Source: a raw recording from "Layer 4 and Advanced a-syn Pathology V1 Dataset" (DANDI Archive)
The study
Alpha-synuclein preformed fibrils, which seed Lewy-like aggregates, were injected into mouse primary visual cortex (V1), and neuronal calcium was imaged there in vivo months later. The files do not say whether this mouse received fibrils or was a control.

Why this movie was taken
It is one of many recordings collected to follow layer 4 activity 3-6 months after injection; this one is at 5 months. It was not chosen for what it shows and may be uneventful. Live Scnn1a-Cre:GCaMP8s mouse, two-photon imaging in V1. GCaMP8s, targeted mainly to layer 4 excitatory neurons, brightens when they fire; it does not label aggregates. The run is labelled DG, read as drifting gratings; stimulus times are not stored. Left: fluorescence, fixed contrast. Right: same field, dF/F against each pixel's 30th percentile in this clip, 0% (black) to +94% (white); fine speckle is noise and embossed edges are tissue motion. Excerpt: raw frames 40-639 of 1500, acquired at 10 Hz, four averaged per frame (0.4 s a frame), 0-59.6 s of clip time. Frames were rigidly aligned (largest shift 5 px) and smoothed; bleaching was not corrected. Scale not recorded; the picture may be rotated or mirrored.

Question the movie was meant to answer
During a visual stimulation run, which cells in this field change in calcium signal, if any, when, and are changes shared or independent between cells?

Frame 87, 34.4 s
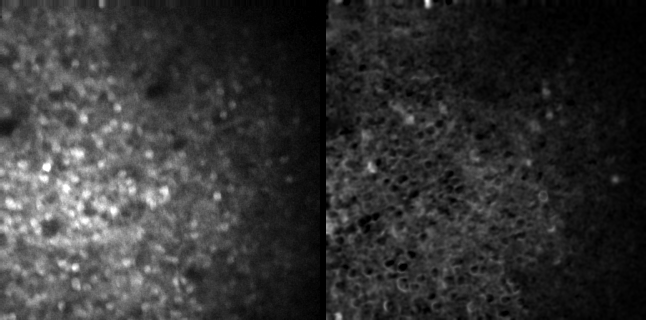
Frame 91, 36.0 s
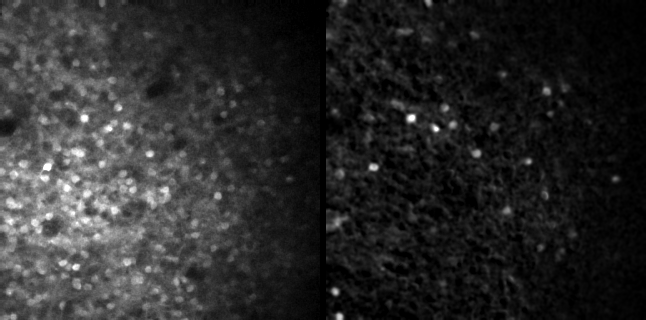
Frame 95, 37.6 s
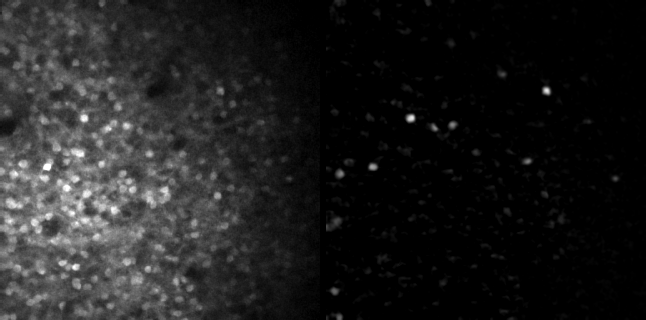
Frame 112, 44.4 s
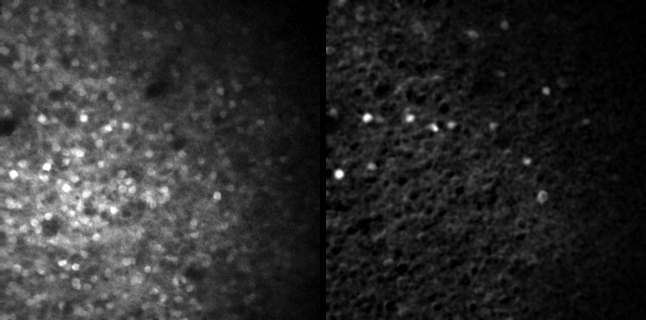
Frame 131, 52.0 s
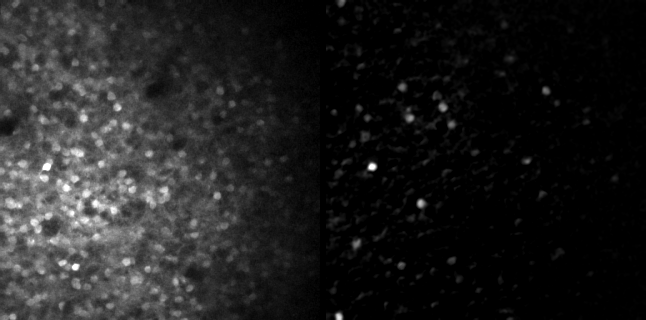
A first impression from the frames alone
Two separate neighbour pairs switch their leading cell in the same 1.2 s window. At 44.4 s the edge neuron is at the ceiling and its neighbour is weak; by 45.6 s the edge neuron is much weaker and the neighbour is near the ceiling. The upper middle pair reverses in the same interval. Other cells stay bright, and quiet somata do not change with them. The shared onset at 45.6 s may therefore be a reassignment of activity as well as recruitment. Inference: a change of grating, or a network switch, would suppress some cells as it drives others. The edge pair had exchanged in the opposite direction between 37.2 and 38.8 s.

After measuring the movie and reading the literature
Two cell pairs swap brightness, compatible with chance
In two pairs of nearby cells in mouse visual cortex the brighter cell changed at about the same moment, but the fading cells began to fade about a second before the others lit up, and two such swaps together are compatible with chance among cells that share the times at which they switch on.

Two of two named pairs do reverse. Between 44.4 and 45.6 s the edge cell falls from 80 to 47% above baseline as its neighbour rises from 26 to 73%; in the upper pair one source falls from 59 to 22% and the other rises from 40 to 76%. Measuring areas of three sizes agree, and quiet cell bodies vary by only about 4% over the same interval. Two cautions: the rising edge cell saturates the fluorescence panel, so its rise rests on the right panel alone, and its lead lasts only moments.

The cause cannot be tested, because stimulus times, behaviour and unaveraged traces are missing. What can be tested does not support an exchange of activity. In both pairs the fading cell started down at 43.6-44.0 s, about 1.2 s before the large rise in the other; one riser was itself fading until 44.8 s. More widely, 10 of 17 active cells fall between 43.6 and 44.8 s; 6 of these rebound by 45.6 s and 3 keep falling, while 5 others rise without a fall. The pairs are a part of that shared change.

Nearness adds nothing significant. In this window 2 of 11 near pairs and 7 of 125 far pairs reverse, p=0.16. Keeping the cells' timing and shuffling only their positions gives two near reversals together somewhere in 54% of trials, and in the particular window tested in 10.5%. Reversals of the same kind occur in five of five other movies, in none above the mean of shifted traces, though in one the largest cluster just passes its shuffled limit.

Some measurements lean the other way: the edge cells' traces are anticorrelated (-0.42), the upper source fades somewhat faster than at other times, and near pairs reverse a little more often than far pairs in two of six movies.

Averaging four frames could blur the order within 0.4 s, but not create a 1.2 s lead. Alignment, baseline and excerpting are common to all cells and would not make cells 16 px apart change oppositely. Sharpness falls at 44.4 s, so axial movement may add to the shared dip.

Cells respond at shared times. Gratings seen by differently tuned cells are the likeliest pacing, by inference; arousal is possible. A fixed rhythm is not established. Mixed tuning among near neighbours in mouse V1 is already known. The record does not mention these pairs, and the mouse's treatment is unknown, so nothing here bears on synuclein.

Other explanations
1. Change of grating between differently tuned cells, without competition: contained in the best reading and plausible; untested. Falls first and rises second would suit one grating ending and another starting. 2. Active local suppression or reassignment (about 8%): for, U1's quick fall, E1-E2 correlation -0.42, and a non-significant near excess; against, order of events, weakly positive frame-to-frame correlations (0.20 and 0.16, though all-pair mean is 0.23), no excess over position shuffles. 3. Arousal or movement pacing the shared times (about 15%): field brightness rises about 10% at 44.4 s; behaviour not recorded. 4. Axial movement (about 7% as main cause): for, sharpness dip and a 3.7% median quiet-soma change, within the movie's 2.1-5.0% range; against, changes here are 33-47 points and go opposite ways 16 px apart. 5. Clipping: limits peak times, but none of the four centres is at the right-panel ceiling in frames 112-114.

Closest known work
Nearest opened: PMC4974656 (passages): two-photon imaging of alert mouse V1 with flashed gratings shows diverse tuning, with only weak clustering over about 40 um. Same: close neighbours can prefer different gratings. Differs: layer 2/3, known stimuli, tuning rather than single transitions. Left as new: one unaligned example, not a new phenomenon. PMC6971207 (passages): Scnn1a layer 4 calcium responses to gratings; same cell class; differs in endoscope and familiarity design. PMC8643497 (passages): fibril-seeded mice, pairwise correlations in S1, raised during whisking; differs in area, stimulus and measure. Not opened, search extract only: PMC5078743, PMC7092962.

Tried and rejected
Excess of near-pair reversals: 6 against a circular-shift mean of 11.4, but that null destroys shared timing, so the position shuffle is preferred: no significant excess. A fixed 3.3 s rhythm, claimed in my first draft, is withdrawn: 36-48 s gives 3.15 s, 48-60 s gives 1.95 s, 0-36 s gives 4.25 s; other movies peak at 2.3-4.0 s. Onsets do cluster, near 35, 38.4, 41.6, 44.8, 48.8, 54.8 and 58.4 s, but 49-53 s is not clean. The decay fit for E1 at 36.8-38.8 s is uninformative because the trace dips and recovers.

